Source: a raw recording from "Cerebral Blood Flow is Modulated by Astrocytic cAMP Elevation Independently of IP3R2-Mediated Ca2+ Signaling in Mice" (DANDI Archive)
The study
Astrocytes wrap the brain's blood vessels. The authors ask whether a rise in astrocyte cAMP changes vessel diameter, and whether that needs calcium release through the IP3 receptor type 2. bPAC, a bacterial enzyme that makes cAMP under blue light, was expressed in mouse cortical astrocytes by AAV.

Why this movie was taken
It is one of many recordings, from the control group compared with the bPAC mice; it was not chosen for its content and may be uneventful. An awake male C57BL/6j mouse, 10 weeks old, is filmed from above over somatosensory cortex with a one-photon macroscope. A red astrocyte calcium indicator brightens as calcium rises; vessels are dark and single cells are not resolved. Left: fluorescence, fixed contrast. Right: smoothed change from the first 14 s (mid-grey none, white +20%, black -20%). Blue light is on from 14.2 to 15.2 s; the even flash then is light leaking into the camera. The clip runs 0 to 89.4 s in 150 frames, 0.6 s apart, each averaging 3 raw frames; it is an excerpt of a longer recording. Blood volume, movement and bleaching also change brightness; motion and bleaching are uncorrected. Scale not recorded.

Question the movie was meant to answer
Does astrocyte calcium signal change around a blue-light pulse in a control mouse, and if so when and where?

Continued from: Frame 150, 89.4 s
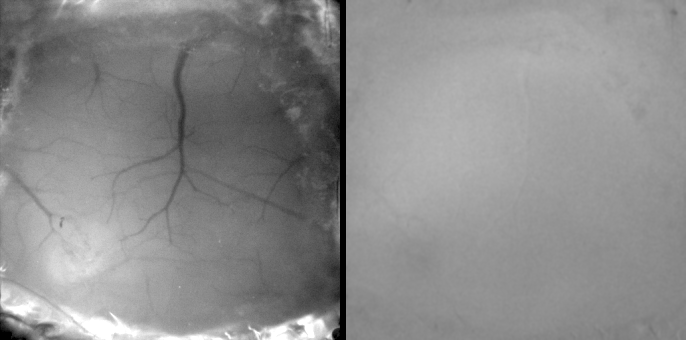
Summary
Astrocytes link neurons to blood vessels through their endfeet. In other work, arousal-released noradrenaline raises their calcium through IP3 signalling. Here the cortex alternated between quiet periods and four irregular, shared brightenings. The first began between 6.6 and 7.2 s, before the light, climbed steadily to about 10 to 12% above average near 10 s, and had reversed by 13.8 s. Blue light lifted the signal to about 11% at 14.4 s, and by 15.6 s it was within about 1% of its pre-light level. A trough near 18 to 22 s led into a second rise, to about 2 to 3% by 26.4 s. The third began near 61 s, reached about 3%, and collapsed by 66.6 s. The fourth began near 87 s and was still rising at 89.4 s. Smaller brightenings of about 2%, each lasting 2 to 3 s, came near 36, 39, 45, 53, 58 and 73 s. In the large episodes the vessels brightened before the tissue, and as the three completed ones ended the vessels darkened. The brain shifted slightly as the third and fourth began. Calcium, blood volume and movement are therefore probably mixed. Arousal is a likely trigger, but behaviour was not visible. Another awake recording of this mouse shows similar episodes, whereas one under anaesthesia shows only a slow decline of about 4%, which supports dependence on the awake state.

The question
I saw no clear light-locked astrocyte calcium response, so the movie answers the question only partly. The jump at 14.4 to 15.0 s is mainly blue light. What remains at 15.6 s, about 1%, is strongest in the vessels and gone by 16.8 s, so it is more likely vascular or movement than calcium. In one bPAC mouse of the same study, by contrast, the signal stayed more than 20% up just after the light and faded over about 5 s. The second rise, starting 7 to 8 s after the light, is the only large candidate for a delayed effect. A similar brightening at 7.2 to 10.2 s preceded the pulse, and others came near 61 and 87 s, so spontaneous activity is likelier. The other awake recording of this mouse also brightened near 9 s and 26 s, which may be chance but means repeated trials are needed. When they occurred, the large changes were cortex-wide and strongest beside the trunk. One pulse, a baseline containing an episode, and mixed signals leave a small or delayed response possible.

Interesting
1. The territory beside the trunk gained most in all four large rises and lost most in the three completed falls, but it did not rise before its immediate neighbours. It may receive stronger arousal input, or differ in indicator expression or blood supply. I am confident of the pattern, not its cause. Mapping a calcium-insensitive fluorophore alongside the indicator, with and without adrenergic block, would test this.

2. Vessels brightened first and then darkened relative to tissue as the first three rises collapsed (11.4, 27.0 to 28.2 and 65.4 s), without measurable widening, and tissue then kept dimming. Locomotion briefly lowers haemoglobin in large draining veins before cortical blood volume rises (PMC11931294), so the trunk may empty and then refill. I am confident of the order, but only moderately of this explanation. Simultaneous haemoglobin reflectance imaging and two-photon diameter measurements would test it.

3. The long troughs contained small brightenings of about 2%, nearly equal across the cortex and largely shared by the outer rim, sometimes with the same bright-then-dark vessel sequence. They could be brief fidgets that change blood volume with little calcium; confidence is low because behaviour was not recorded. Pupil, whisker and locomotion tracking would test this. The slow sinking of the floor, from about 5 to 6% below average, is small enough to be bleaching.

